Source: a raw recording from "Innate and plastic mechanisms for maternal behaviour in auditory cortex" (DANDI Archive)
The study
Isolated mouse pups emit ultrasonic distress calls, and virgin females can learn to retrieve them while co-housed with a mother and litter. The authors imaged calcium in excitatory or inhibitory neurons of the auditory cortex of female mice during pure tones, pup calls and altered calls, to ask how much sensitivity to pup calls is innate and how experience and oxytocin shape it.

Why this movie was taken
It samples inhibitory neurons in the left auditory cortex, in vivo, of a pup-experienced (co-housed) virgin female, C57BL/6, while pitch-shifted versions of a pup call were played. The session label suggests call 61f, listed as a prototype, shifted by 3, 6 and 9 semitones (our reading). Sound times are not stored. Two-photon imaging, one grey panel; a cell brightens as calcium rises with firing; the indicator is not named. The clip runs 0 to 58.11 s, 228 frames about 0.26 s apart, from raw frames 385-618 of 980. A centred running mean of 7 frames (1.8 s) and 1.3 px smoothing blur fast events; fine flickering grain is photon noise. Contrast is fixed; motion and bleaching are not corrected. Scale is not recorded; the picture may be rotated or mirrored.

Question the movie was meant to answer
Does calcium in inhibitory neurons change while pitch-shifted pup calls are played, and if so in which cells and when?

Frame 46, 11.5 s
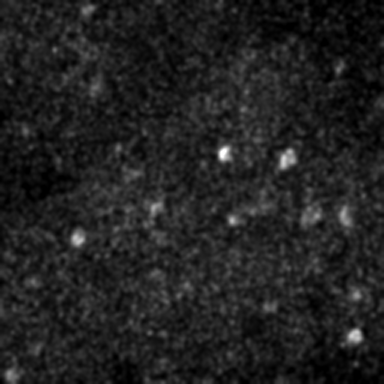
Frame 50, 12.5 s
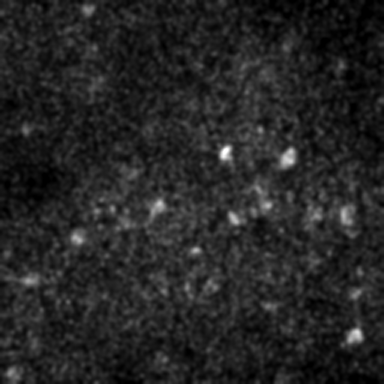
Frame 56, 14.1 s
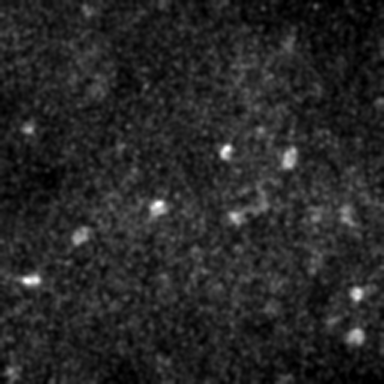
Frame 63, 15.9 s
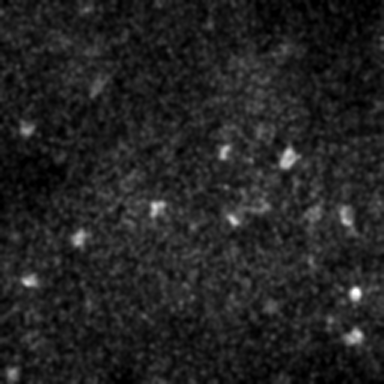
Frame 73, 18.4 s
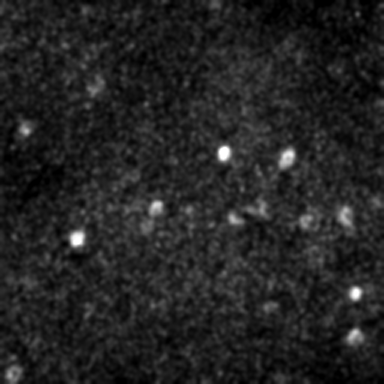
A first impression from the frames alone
One interneuron enters a high-calcium state lasting over 20 s and leaves it gradually. Seen: the soma is faint before 10 s apart from a modest rise near 6.7 s, brightens at 10.2-11.5 s, narrows at 14-16 s, is saturated for most of 18-37 s with a dip near 33 s, then falls over several seconds while nearby cells keep their signal. Brief-call responses would normally be shorter. Inference: sustained excitation, plateau-like or persistent firing, neuromodulation, or poor calcium clearance in an unhealthy cell. The narrowing and changes in outline mean depth contributes to some extent.

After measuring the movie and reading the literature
Long interneuron calcium rise, not one cell alone
One inhibitory neuron in a mouse's auditory cortex stayed bright for about 27 seconds while six of ten measured neighbours were also brighter and the image shifted, but whether a change in the animal's state caused it could not be tested.

An inhibitory neuron in the auditory cortex of a pup-experienced female shows a long calcium rise. It is real in the pixels, but it is one cell and one episode, it did not happen alone, and its cause is untested.

In raw units, after registration, the cell begins rising at about 10 s, averages 542 over 18-30 s against a later level of 107, dips at 33-34 s, peaks again near 36 s and falls with a time constant of about 2.7 s. A 1.8 s running mean cannot create this, though it may fuse faster transients, and display clipping flattens the top. Clipping also accounts for the apparent change of size: unclipped area and position hardly change.

Six of ten other measured cells were also raised at 18-30 s; three were not, and one only slightly. Neuropil rose, and the field shifted by about 4 px starting within about 1 s. This suggests a movement or arousal bout. But the coupling of this cell to the field fails the tests available: p=0.08 with the other cells, 0.10 with neuropil and 0.27 with displacement here, and no coupling in a second recording of the same field, where the cell was brightest while neuropil was lower than in a displaced epoch. It also stayed bright at 34-38 s after neighbours and displacement had returned. Only the ring-shaped neighbour tracks it in both recordings. The state reading is therefore held at about 50%, with a cell-specific bout at about 20%.

Focus change alone is unlikely but not excluded: similar lateral displacement did not brighten the cell in the second recording, while four other cells follow displacement in both.

Sound times were not stored, but neuropil repeats every 40 frames (10.24 s) at identical raw-frame phase in 3 of 3 pitch-shift recordings and in 0 of 3 with other protocols, a probable sound clock. The cell first rises mid-interval and is not phase-locked; it does rise after two inferred sounds, near 3 and 34 s, falls after one and is nearly flat after the last two.

No region out of 100 in five other movies stayed above half-maximum for 12 s, whereas 3 of 12 did here, one longer than this cell.

Sustained or state-linked interneuron activity is known elsewhere; the nearest paper opened is PMC5030095 in visual cortex. Barrage firing has similar durations but was induced by electrode. What is left as new is a single unexplained example. The source paper could not be opened. Decisive checks: the full unclipped trace, pupil or running records, and a calcium-independent label.

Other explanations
(a) Cell-specific bout unrelated to any field-wide state (ordinary spontaneous firing or local input), about 20%. For: T uncoupled from population, neuropil and displacement in rec_15980576; T stays at 410 at 33.5-38.1 s when the other cells' mean (z -0.19) and displacement are back near rest. Against: 6 of 10 co-raised.
(b) Axial displacement alone, about 8%. For: a lateral shift accompanies the onset; c2, c6, c9 and c10 follow displacement in both movies. Against: unclipped area and centroid steady; 5-fold change while c5 is 0.95-fold; similar lateral displacement in rec_15980576 does not brighten T (242 versus 241), though its absolute depth there is unknown. Static-texture correlations fall a little in displaced windows (0.76-0.79 versus 0.79-0.83), so some depth change is possible. c9 is not a clean reference, since it follows displacement.
(c) Direct response to pitch-shifted calls, about 10%. For: T rises after the inferred 3.1 and 33.8 s times (110 to 214, 378 to 466). Against: first rise is mid-interval; T falls after 13.3 s (384 to 290) and is nearly flat after 44.0 and 54.3 s (122 to 135, 73 to 77) while neuropil rises; 23.6 s is clipped.
(d) Cell-autonomous persistent or barrage firing, about 7%. For: duration; T outlasts the displacement. Against: co-active neighbours, graded dips, no electrophysiology.
(e) Unhealthy cell or poor calcium clearance, about 5%. Against: returns to baseline with tau 2.7 s, shorter bouts too, active again in the other recording.

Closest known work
Nearest opened: PMC5030095 (passages), two-photon calcium imaging of VIP, SST and PV interneurons in awake mouse V1; activity rises with locomotion, depending on context. Same: interneuron calcium linked to state, if our reading holds. Differs: visual cortex, running measured, subtypes known. Left as new: only one example cell and episode in auditory cortex of a pup-experienced female, with state unmeasured.
PMC10238096 (opened, passages): cholinergic axons stay active through prolonged whisking; VIP-ChAT interneurons are heterogeneous during walking and whisking. Differs: dorsal cortex, behaviour recorded.
PMC6751373 (opened, passages): auditory cortex, movement versus VIP activation; cites raised firing of putative inhibitory units during movement. Differs: not this kind of single-cell calcium record.
PMC8058405 (abstract only): running and VIP circuitry in auditory cortex.
PMC3952511 (opened, passages): barrage firing in neurogliaform cells, mean 35.7 s in vivo under anaesthesia. Similar duration; induced by electrode current.
PMC4460767 (opened, passages): VIP cells in A1 under anaesthesia; background.

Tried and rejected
Lateral drift as the cause: registered traces keep the event. Bleaching: T rises and falls while c5 stays near constant. Axial shift alone: opposed, not excluded. Sound locking: a 40-frame fold locks neuropil but not T. State coupling of T: suggestive in one movie (p 0.08-0.10), absent in the second. A 4 s rhythm in c5 was dropped (no such autocorrelation peak; not sound-locked, p=0.34). Averaging and excerpting: a 7-frame running mean cannot make a 15-27 s rise, but it can merge separate transients, lengthen the fall and hide onset order; clipping flattens the top; the clip is 234 of 980 raw frames, so recurrence and base rate are unknown, and the excerpt cuts the bout in rec_15980576. One script failed on a library argument.

